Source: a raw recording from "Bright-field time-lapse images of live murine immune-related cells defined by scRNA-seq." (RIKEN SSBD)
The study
The depositors filmed single live mouse cells, then isolated each with an automated cell picker and profiled it by single-cell RNA sequencing, which gave its type. One set covers three cell lines (T cell, leukemia, hematopoietic progenitor), the other primary blood CD4+ T, CD8+ T and B cells.

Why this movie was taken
It is one of many recordings pairing a cell's label-free appearance with its sequencing-defined type; it was not chosen for any event and may be uneventful. The cell was assigned to the leukemia line; the three lines were apparently imaged as a mixture (inferred from the file name). Greyscale bright field, Nikon Ti2-E, 20x objective, one focal plane, no reporter; brightness is optical contrast and depends on focus. 30 frames, 1 min apart, 0 to 29 min. Field 32 x 32 µm, enlarged 4x to 400 x 400 px (0.08 µm per pixel as shown), fixed contrast, no frames dropped or averaged. The crop appears re-centred on the cell in each frame (inferred), so travel across the dish cannot be read. No treatment or control is recorded; medium, temperature and substrate are unknown.

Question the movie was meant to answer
What do the outline, interior texture and any protrusions of this cell look like, and do they change over 29 min?

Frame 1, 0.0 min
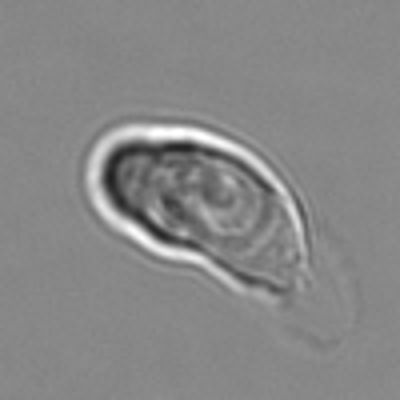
This is a single living mouse cell, later assigned by its RNA to the leukemia line. Blood-lineage cells of this kind carry a large nucleus in a thin shell of cytoplasm, bounded by a contractile actin-myosin cortex. In motile leukocytes generally, Arp2/3-branched actin pushes out a flat lamellipodium at the front, while myosin II squeezes the rear. The recording asks how stable that organisation is over 29 minutes without treatment, so shape and texture can be set beside the transcriptome.

The cell is already polarized: its body is elongated, roughly 19 by 9 µm, with a thick, rounded end whose strong refractive edge implies height. At the opposite, tapering end it spreads a very thin sheet, visible only as a faint curved margin a few micrometres beyond the body. Such low contrast suggests organelle-free, actin-filled cytoplasm, so this is probably a lamellipodium and the leading edge, though one frame cannot show whether it is advancing or is a retracting remnant. The curved contours in the mid-body probably mark the nucleus, with a nucleolus possibly inside, and the coarser texture toward the rounded end probably reflects crowded organelles. The continuous outline, without blebs, argues for an intact cell.

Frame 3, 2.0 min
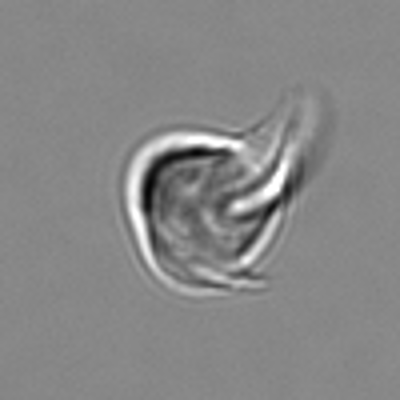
The cell tore down one protrusion and built another, but kept both on the side away from its rounded end, so its polarity is being reshaped rather than lost. By 1 min the tapering end had drawn in, leaving a compact body of about 14 by 12 µm. A very faint sheet still borders the protrusive side, reaching roughly 4 µm beyond the body between a small tuft and the place where the next protrusion appears. Cortical actomyosin contraction with loss of adhesion probably drove the rounding, and the smooth outline suggests the membrane stayed intact.

By 2 min the cell has raised a curved sheet reaching about 6 µm beyond the body, roughly 80° around the margin from the sheet at 0 min. A strongly refractive ridge runs from it back across the body, and its outer part is blurred, so this is probably a ruffle folding upward out of focus; a smaller fold lies along the opposite margin. The faint sheet at 1 min fills the gap between the two sites, which suggests that one protrusive zone swung round the cell or lifted off the substrate. Fresh growth is also possible: free-standing sheets of neutrophil-like cells grow at about 12 µm per minute (PMC5614560), fast enough to build this within one interval.

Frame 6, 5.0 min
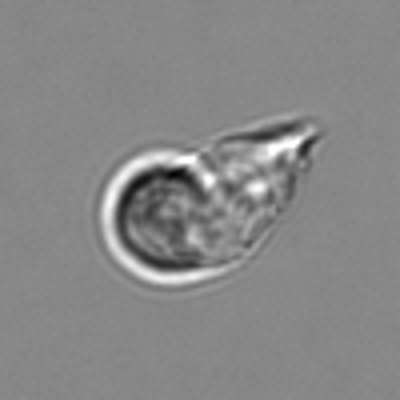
The cell keeps protruding from one side and then moves part of its body into that side, so its one-sided organisation outlasts any single protrusion: the protrusive region has stayed opposite the rounded end, although its shape changes every minute. The large ruffle subsided by 3 min, leaving a smooth ovoid of about 15 by 11 µm with a small tuft and a faint sheet reaching roughly 5 µm beyond it. By 4 min that sheet was more textured and folded at its margin, probably from renewed branched-actin assembly.

By 5 min the cell is about 19 µm long, and granular cytoplasm fills a flatter, tapering lobe with a weakly refractive edge, implying that organelles have followed the protrusion. A notch on one flank separates this lobe from a rounded, thicker end about 10 µm across, which may hold the nucleus. Local myosin II contraction could make the notch, but so could a membrane fold. Forward travel cannot be judged in the re-centred crop.

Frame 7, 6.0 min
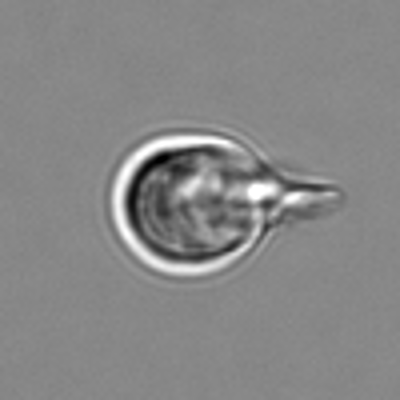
The cell has rounded up its body again while keeping a protrusion on the same general side, so the broad lobe at 5 min was a brief shape rather than a settled new front. Within one minute the notch has gone and the granular cytoplasm has merged into one compact body of about 12 by 11 µm. The strongly refractive edge now wraps most of the body, implying it has become thicker and rounder. Cortical myosin II tension, with weakened adhesion under the lobe, probably drove this, and the loss of the notch argues against a lasting constriction. In the re-centred crop, organelles withdrawing from the lobe and the thick end flowing forward into it would look alike.

What remains outside is a narrow projection about 5 µm long, with a refractive ridge and a fainter flap beside it. It is probably a folded or collapsed part of the sheet, but a trailing, uropod-like tail is also possible, so calling this side the front remains unproven.

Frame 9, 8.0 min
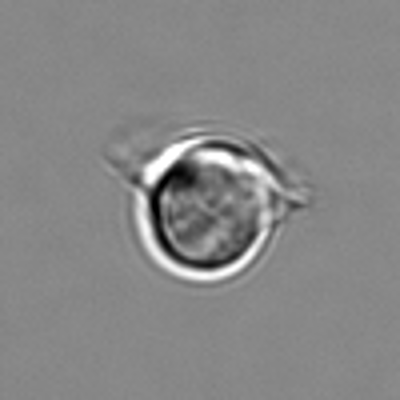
The cell has shrunk its old projection and now shows a thin sheet on the side that had been smooth and rounded, so the one-sided arrangement kept through the first seven minutes has broken down. At 7 min the projection still stood at the original end, but it had broadened at its base and split into two refractive ridges, which suggests a folding sheet rather than a stiff tail.

By 8 min only a tuft about 3 µm long remains there. The body is nearly circular, about 12 µm across, probably rounded by cortical tension and weak adhesion. A faint sheet, possibly new branched-actin growth, reaches roughly 3 µm from the opposite flank. A bright ridge along the margin between the two sites raises another possibility: one sheet draped around the body, or a cell that rolled. Sheet growth with tuft loss would fit a front-rear reversal, but one frame cannot establish it.

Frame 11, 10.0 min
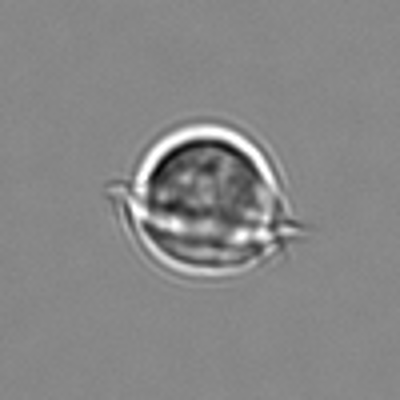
The cell stays rounded, but a sheet-like fold now appears to wrap its body, so the thin sheet and the tuft at 8 min were probably parts of one membrane structure. That makes the front-rear reversal I considered then less likely. At 9 min a strong refractive ridge crosses the body and emerges as a spike on one flank only. By 10 min it lies on the other side of the cell's middle and projects about 2 µm from both flanks, as an actin-supported sheet would if seen nearly edge-on.

If it is the same ridge, it crossed about 6 µm of the body in two minutes. A weakly attached cell rolling with its sheet could produce this, and the rearranged granular texture would fit, but so could a ruffle travelling over the surface by actin assembly and retraction; one focal plane cannot separate them. The body remains about 12 µm across with no matched indentations, arguing against a division furrow.

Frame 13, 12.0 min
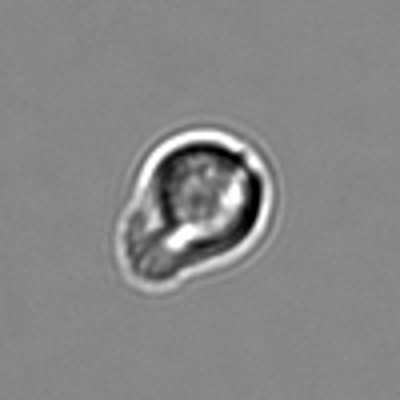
The cell has gathered most of its visible protrusive membrane to one flank and then widened it into a blunt lobe, regaining a one-sided shape after the rounded phase. At 11 min no strong fold crosses the roughly 11 µm body. A tapering, ridged projection about 4-5 µm long stands on one flank, with a small nub almost exactly opposite it. Because the nub and the projection sit at opposite points, as the two spurs did at 10 min, the sheet may still wrap the body with its middle out of focus.

By 12 min a smooth-edged lobe about 6 µm wide occupies nearly the same side and merges with the body, making the cell about 15 µm long. Its textured, creased interior suggests a re-spread sheet with cytoplasm entering it, as at 5 min, rather than a clear pressure-driven bleb. Renewed branched-actin growth probably drives this, though a tilting cell could simply show the sheet face-on. A refractive band again curves across the body, from a nick on the flank opposite the lobe to the lobe's base, so a fold probably still drapes the body; the rounded area it borders may be the nucleus.

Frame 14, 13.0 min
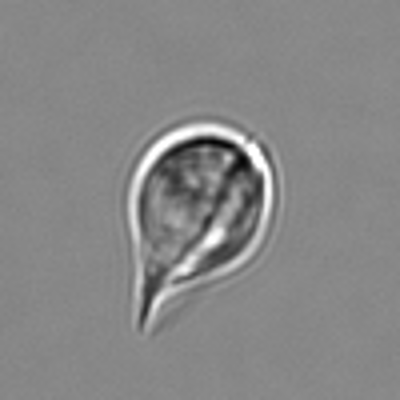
The cell has exchanged its blunt lobe for a narrow tail within a minute, so the re-spreading at 12 min did not become a stable front. The body is now a smooth teardrop about 11-12 µm across, drawing into a dark, pointed process about 4-5 µm long on the same flank. The refractive fold has straightened into a band running from the persistent nick on the opposite flank to the tail's base, which suggests that fold and tail belong to one continuous sheet.

Probably the sheet turned from face-on to nearly edge-on, favouring the tilting explanation over fresh actin growth for the lobe. Alternatively, myosin II contraction pulled the lobe in around a remaining adhesion, leaving a stretched tail like a uropod or retraction fibre; tension along it could also straighten the fold. Because the band no longer curves around a rounded area, my suggestion that it bordered the nucleus is weakened.

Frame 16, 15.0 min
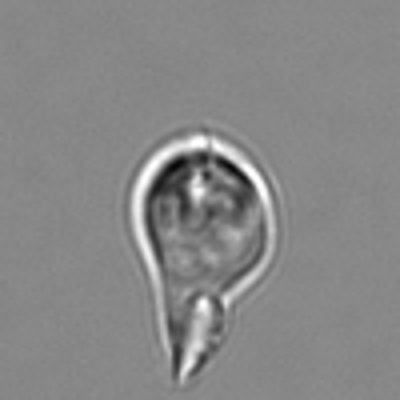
The cell pulled in its tail and then put out a larger projection on the same side, so its one-sided polarity survived while the protrusion itself was rebuilt or reoriented. By 14 min only a ragged tuft about 2 µm long remained on an oval body roughly 14 by 11 µm, and the straight fold had broken into refractive patches. By 15 min the cell is about 20 µm long, with a pointed, ridged projection of some 7 µm that joins the body smoothly on one flank and at a notch on the other.

Free-standing, actin-driven sheets of neutrophil-like cells grow at about 12 µm per minute (PMC5614560), so fresh growth could supply this. Equally, a folded sheet could have swung out of the focal plane and back. Either way, the rapid loss and return, and the broad ridged form, make a passively stretched retraction fibre less likely. The nick vanished at 14 min and then reappeared, once more opposite the projection. Meanwhile the protrusive direction has turned by about 60° since 11 min, and the nick has moved with it. A landmark that turns with the protrusion is probably the far end of the same fold, on a weakly attached cell that pivots as a whole.

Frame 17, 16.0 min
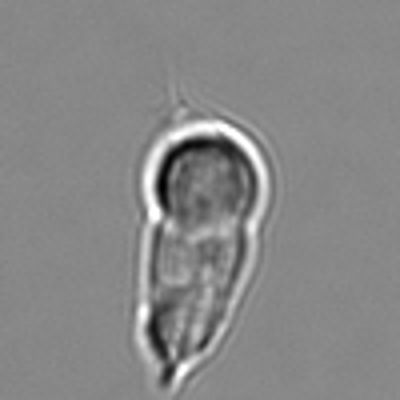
The cell has pushed cytoplasm into its projection and split itself into two compartments, repeating the broad-lobe shape of 5 min more completely. The whole cell is only slightly longer, about 21-22 µm, but the rounded end has narrowed from about 11 to 9.5 µm while the narrow projection has become a lobe about 9 µm wide and 13 µm long, so contents were probably redistributed.

Shallow indentations now face each other on both flanks. They could mark a myosin II constriction, or simply the step where a thick, probably nucleus-filled end meets a flatter lobe. The unequal, differently textured halves and absence of visible chromosomes give little support to division.

Creases converge on the lobe's pointed tip, suggesting either tension toward an attachment or a pleated sheet. Beyond the rounded end, a faint sheet margin and a fine thread some 4 µm long have appeared. They could be a new lamellipodium, or retraction fibres left behind the cell. Other cells of this line favour the second reading: two in the same image set keep a tail or knob at one pole, trailing fine threads, while pleated ruffles work at the opposite pole. By that comparison the rounded end would be the rear, but travel cannot be seen here.

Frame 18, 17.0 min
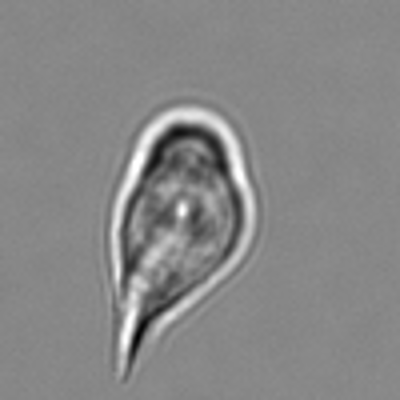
The cell has merged its two compartments into one tapering body, so the waist at 16 min was another brief state and a settled division furrow is now less likely still. The facing indentations have softened into shallow shoulders nearer the rounded end, which has narrowed from about 10 to 8 µm while the middle has widened to about 11 µm. Contents have probably moved out of that end, perhaps squeezed by cortical myosin II, though a change in tilt could also redraw these widths.

The broad lobe's tip has narrowed into a tail about 6 µm long, with a refractive ridge continuing into the body. As at 13 min, it may be a folded sheet seen edge-on or a uropod under tension. The thread and sheet margin beyond the rounded end are gone, so neither was a lasting new front. A roughly 1 µm bright spot now lies mid-body, possibly a vesicle, lipid droplet or light focused by a fold.

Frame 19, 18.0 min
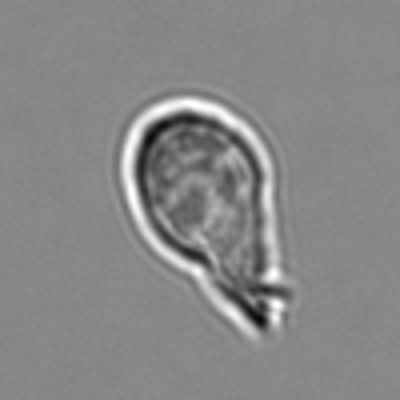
The cell has refilled its rounded end and crumpled its tail, reversing the taper of the previous minute. The rounded end has broadened from about 8 to 11 µm and its shoulders have gone, so contents probably moved back into it as cortical tension rounded the body. The short-lived narrowing therefore looks like reversible squeezing, or a change of tilt, rather than steady forward transport.

The single-ridged tail has become a shorter, broader projection with at least two refractive ridges and a small side prong, one ridge continuing as a fine line into the body. As at 7 min, this favours a pleated, actin-supported sheet over a uropod held taut, although a stretched tail recoiling after losing an attachment could also crumple. The long axis has swung by roughly 35°, consistent with a weakly attached cell pivoting. The bright mid-body spot is gone, so it was probably focused light or a granule that left the focal plane.

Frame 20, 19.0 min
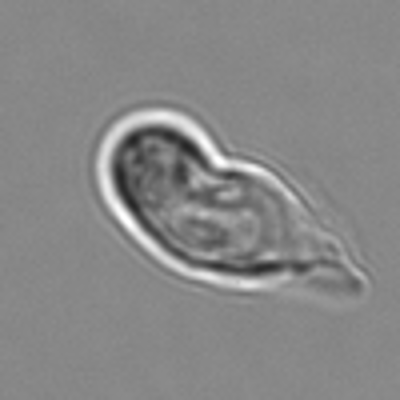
The cell has moved cytoplasm into its crumpled projection and lengthened a little, entering the broad-lobe state for a third time after 5 and 16 min. Within a minute it has grown only from about 20 to 23 µm long, while the rounded end has narrowed from about 11 to 8 µm, so the change is mainly a redistribution of contents. They have probably flowed toward the lobe, pushed by cortical myosin II as branched actin re-spread the pleated sheet, though tilt could contribute; the long axis has swung again, by roughly 40°.

A deep notch indents only one flank, with the opposite flank smoothly curved. This favours a bend or one-sided contraction over a complete contractile ring, so the facing indentations at 16 min need not have been one either. Nested oval contours now lie mid-body, beside and beyond the notch. If they outline the nucleus, it sits partly in the lobe, weakening my earlier placement of it in the thick end. The lobe's weakly refractive margin implies thinning, and a ridge with pale membrane beside it shows the tip is still folded.

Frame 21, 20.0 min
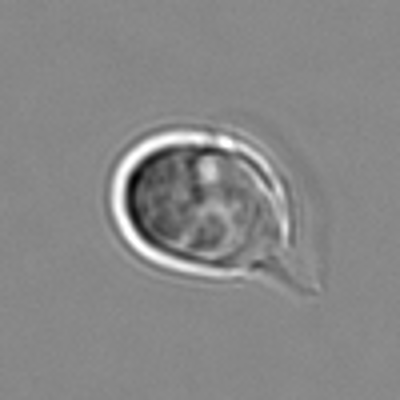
The cell has drawn its broad lobe back into one compact body, ending the third broad-lobe state within a minute, as happened after 5 and 16 min. It has shortened from about 23 to 18 µm, and the strongly refractive edge again wraps most of an ovoid roughly 14 by 11 µm. Cortical myosin II tension with weak adhesion probably drove this. The one-sided notch has filled out, so it was a reversible bend or local contraction.

What remains outside is a thin sheet, its faint margin running some 2-3 µm beyond the formerly notched flank and meeting a pointed process about 4-5 µm long. This suggests that sheet and tail are one membrane structure, with the point being its folded edge; the doubled contour along that flank may be where the sheet joins the body.

The nested ovals have given way to a smaller rounded area and a bright patch, so calling them the nucleus remains insecure. The patch could be a vesicle or focused light.

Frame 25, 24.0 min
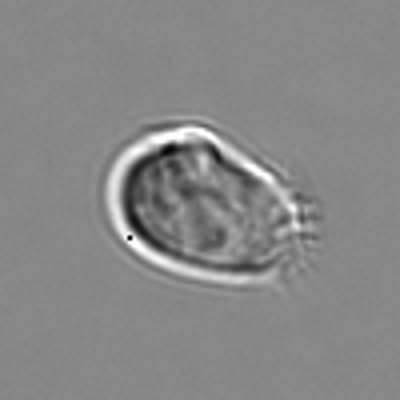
The cell repeatedly spreads and gathers thin membrane, and it moves that activity around its margin as well as folding it. At 21 and 22 min the body is rounded, about 12-13 µm across, and a smooth, faint fan reaches roughly 3-4 µm beyond it, probably a lamellipodium seen nearly face-on.

By 23 min the cell has become a teardrop about 19 µm long, with a dark, pointed tail roughly a quarter-turn around the cell from the middle of the fan. One sheet that swung round and folded edge-on could explain both, but loss of the fan and growth of a new protrusion would look the same at this frame rate. A strongly refractive ridge runs from the tail across the body and is gone a minute later, so it was a surface fold rather than an organelle.

By 24 min granular cytoplasm fills a blunt lobe tipped by several fine ridges up to 2 µm long and about 1-1.5 µm apart. Their short continuations into the body suggest pleats, perhaps gathered by myosin II contraction and stiffened by actin bundles. Filopodia or retraction fibres could look similar. The cell again shows no lasting front.

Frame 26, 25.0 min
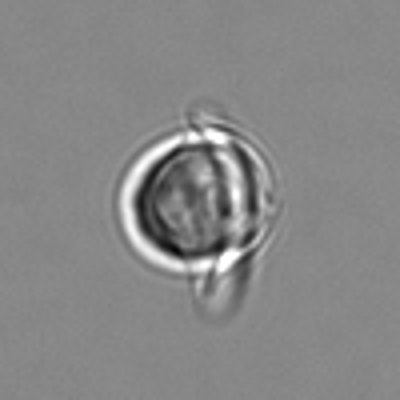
The cell has rounded up again, pulling the granular lobe into a compact body about 12 µm across and swinging its protrusive membrane around the side. Cortical myosin II tension with weak adhesion probably drove the rounding. A strongly refractive, curved band now crosses the body on the former lobe side, running from a blunt flap of about 4-5 µm on one flank to a smaller one of about 2 µm on the other. This repeats the wrap-around state of 10 min and supports a single actin-supported sheet draped around the cell like a collar. The larger flap's soft margins suggest it rises or dips out of the focal plane.

The cell may have rolled relative to its sheet, or a ruffle may have moved over its surface; two separate ruffles plus a fold are also possible. The fine ridges at 24 min have shrunk to a faint unevenness along the former lobe margin, with no threads left behind, which favours transient pleats over anchored retraction fibres. The band ends in flaps rather than indentations, so it is not a division furrow.

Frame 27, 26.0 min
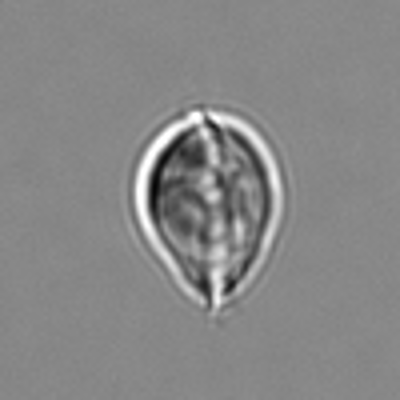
The cell has drawn its flaps in against the body and stretched along the line of its membrane fold, ending the rounded collar state within a minute. The body is now a smooth teardrop about 16 by 12 µm, and the fold runs along its long axis from a nick at the blunt end to a tip barely 1 µm beyond the tapered one. The fold lay near one side at 25 min and now lies near mid-body, about 3 µm across. A weakly attached cell rolling until its sheet is edge-on would explain the move and the vanished flaps together, but a ruffle travelling over the surface could too.

The taper suggests tension along the fold, probably from cortical actomyosin, as at 13 min. The ridge is broken into bright beads, which may be pleats or vesicles beneath it. Running pole to pole without flank indentations, it does not look like a cleavage furrow. The curved contours beside it could be nucleus or organelles.

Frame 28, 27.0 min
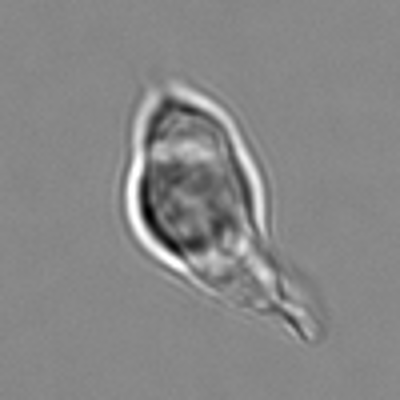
The cell has re-extended and spread its membrane again at the tapered pole, the fourth or fifth return to an elongated lobe-and-tail form. Within a minute it has lengthened from about 16 to 23 µm, matching its length at 19 min, while the body has narrowed from about 12 to 10 µm. Returning to a similar length suggests that a full extension has a limit, perhaps set by the available membrane or by cortical tension. Cortical myosin II probably squeezed contents along the axis as branched actin re-spread the sheet, though tilt could contribute. The lobe's weakly refractive margin implies thinning, and the forked, ridged tail of about 5 µm suggests its edge is still pleated.

The pole-to-pole fold is gone from most of the body and survives only as a ridge entering the tail, so it was a movable surface fold. The opposite end has become a blunt cone with a gap in its refractive edge and a faint trace beyond. This may be an attachment under tension, as possibly at 16 min, or a small new sheet. The diffuse bright band across that end could be a shallow fold or the edge of the nucleus.

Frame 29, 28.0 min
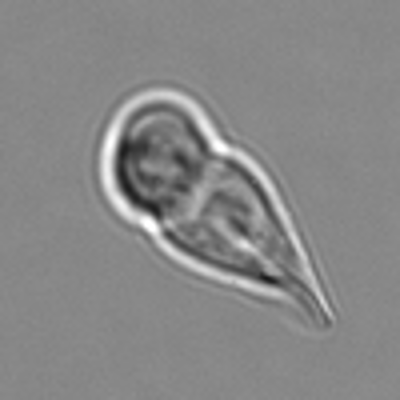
The cell has inflated its blunt end and pinched in behind it, returning to the two-compartment form of 16 min at nearly unchanged length, about 23 µm. The small cone has become a rounded compartment about 9 µm across with a complete refractive edge, so the gap at 27 min was not a lasting attachment.

Facing indentations now mark a waist of about 7-8 µm, crossed by a pale band. A similar band lay beside a shallow flank dip nearer this end a minute ago. If it is the same structure, contents, perhaps including the nucleus, have passed through it into the rounded end. Myosin IIA helps T cells elsewhere squeeze a stiff nucleus through endothelial junctions (PMC3777879), but here no barrier is visible and a cortical ring is a guess; rolling or a draped fold could look similar. Nor does the inflated end have to be the front: other cells of this line in the image set carry a rounded knob behind a neck, with ruffles at the opposite pole.

The lobe's margin is now strongly refractive, suggesting it thickened, and its forked tail has gathered into one point with a ridge running into the body. Unequal compartments and no visible chromosomes still argue against division.

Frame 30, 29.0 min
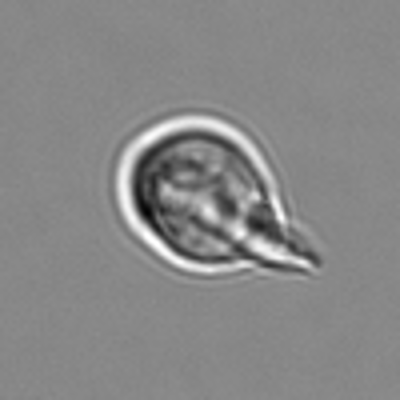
The cell has collapsed its two compartments into one rounded body, so the waist at 28 min lasted about a minute, like the one at 16 min, and is neither a division furrow nor a stable constriction. The cell has shortened from about 23 to 18 µm, and a strong refractive edge wraps a teardrop about 12 µm across, implying thickening. Cortical myosin II tension with weak adhesion probably drove this. If a constriction ring was at work, the lobe's contents may have finished passing through it toward the rounded end. In this re-centred crop, that would look the same as the whole cell rounding up.

The tail remains at the same pole, now about 4-5 µm long, with a thick ridge, a second dark prong and faint membrane beside them. This again favours a folded sheet over a taut uropod. The ridge breaks into bright patches inside the body, probably pleats or vesicles. The recording therefore ends with an intact cell that keeps cycling between rounded and elongated shapes, with its protrusion usually on one side but no proven front.

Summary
This leukemia-line cell continually remodels its surface, probably through the antagonism of two actin systems: branched actin spreading thin sheets, and cortical myosin II rounding the body. Neither was labelled. At 0 min the cell was elongated, about 19 by 9 µm, with a faint sheet beyond its tapered end. It rounded by 1 min, raised a ruffle at 2 min, and moved granular cytoplasm into a broad lobe at 5 min. Through these first seven minutes it protruded only on the side away from its rounded end. From 8 to 10 min it was nearly spherical, about 12 µm across, and by 10 min a fold crossed the body and projected from both flanks. The protrusive side then turned by about 60° between 11 and 15 min, carrying an opposed nick with it. Broad lobes formed again at 16, 19 and 27-28 min, the cell reaching about 23 µm at 19 and 27-28 min, and ridged tails appeared at 13, 17, 23 and 29 min. Most shapes lasted only a minute or two. The outline stayed continuous without clear blebbing, and no division was seen, so the cell was probably viable throughout.

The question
The movie answers partly. Outline and protrusions clearly change: the cell is elongated with a thin sheet at 0 min, round with a crossing fold at 10 min, tapered into a tail at 17 and 29 min, and blunt with fine ridges at 24 min. Protrusion was usually one-sided, but its direction swung around the cell and no stable front was established. Interior texture is granular and rearranges between frames, with transient bright patches and curved contours; the nucleus cannot be identified securely. One focal plane cannot separate growth from tilting or rolling, one-minute sampling misses the transitions, and re-centring hides travel. Another leukemia-line cell in the image set showed the same tufts and crossing folds, and two others kept a lasting tail or knob opposite ruffles, which this cell did not. One progenitor-line recording showed only low bumps on a compact body. These few cells hint at a line-specific behaviour but cannot establish it.

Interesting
First, some of the fans, tails, tufts and crossing folds may be views of one sheet draped over a weakly attached cell. The best evidence is that whenever a fold joined a protrusion to a nick or second spur (10, 12, 13 and 26 min), the two lay nearly opposite each other. I am moderately confident for those frames and less so for the whole movie. Neutrophil-like cells build free-standing sheets that start as ridges across the cell surface and grow about 12 µm per minute (PMC5614560), so new ruffles each minute remain possible. Fast volumetric imaging of a membrane dye and F-actin reporter would decide.

Second, the cell repeatedly lengthened and rounded up within about a minute, without settling into a front. This could reflect contractility outcompeting adhesion. The shape changes are clear, the cause is a guess. Filming at seconds per frame on ICAM-1 or fibronectin, with or without ROCK or Arp2/3 inhibition, would test it.

Third, facing indentations at 16 and 28 min vanished or softened by the next frame, and at 16 min a fine thread stood beyond the rounded end. The waist could be a myosin II constriction, or a neck like the one behind the rear knob of a related cell, which would make the ridged, pleated pole the front. Confidence is low. Live myosin II, F-actin and DNA labels in an uncropped field would show whether myosin gathers at the waist, where the nucleus sits and which end leads.

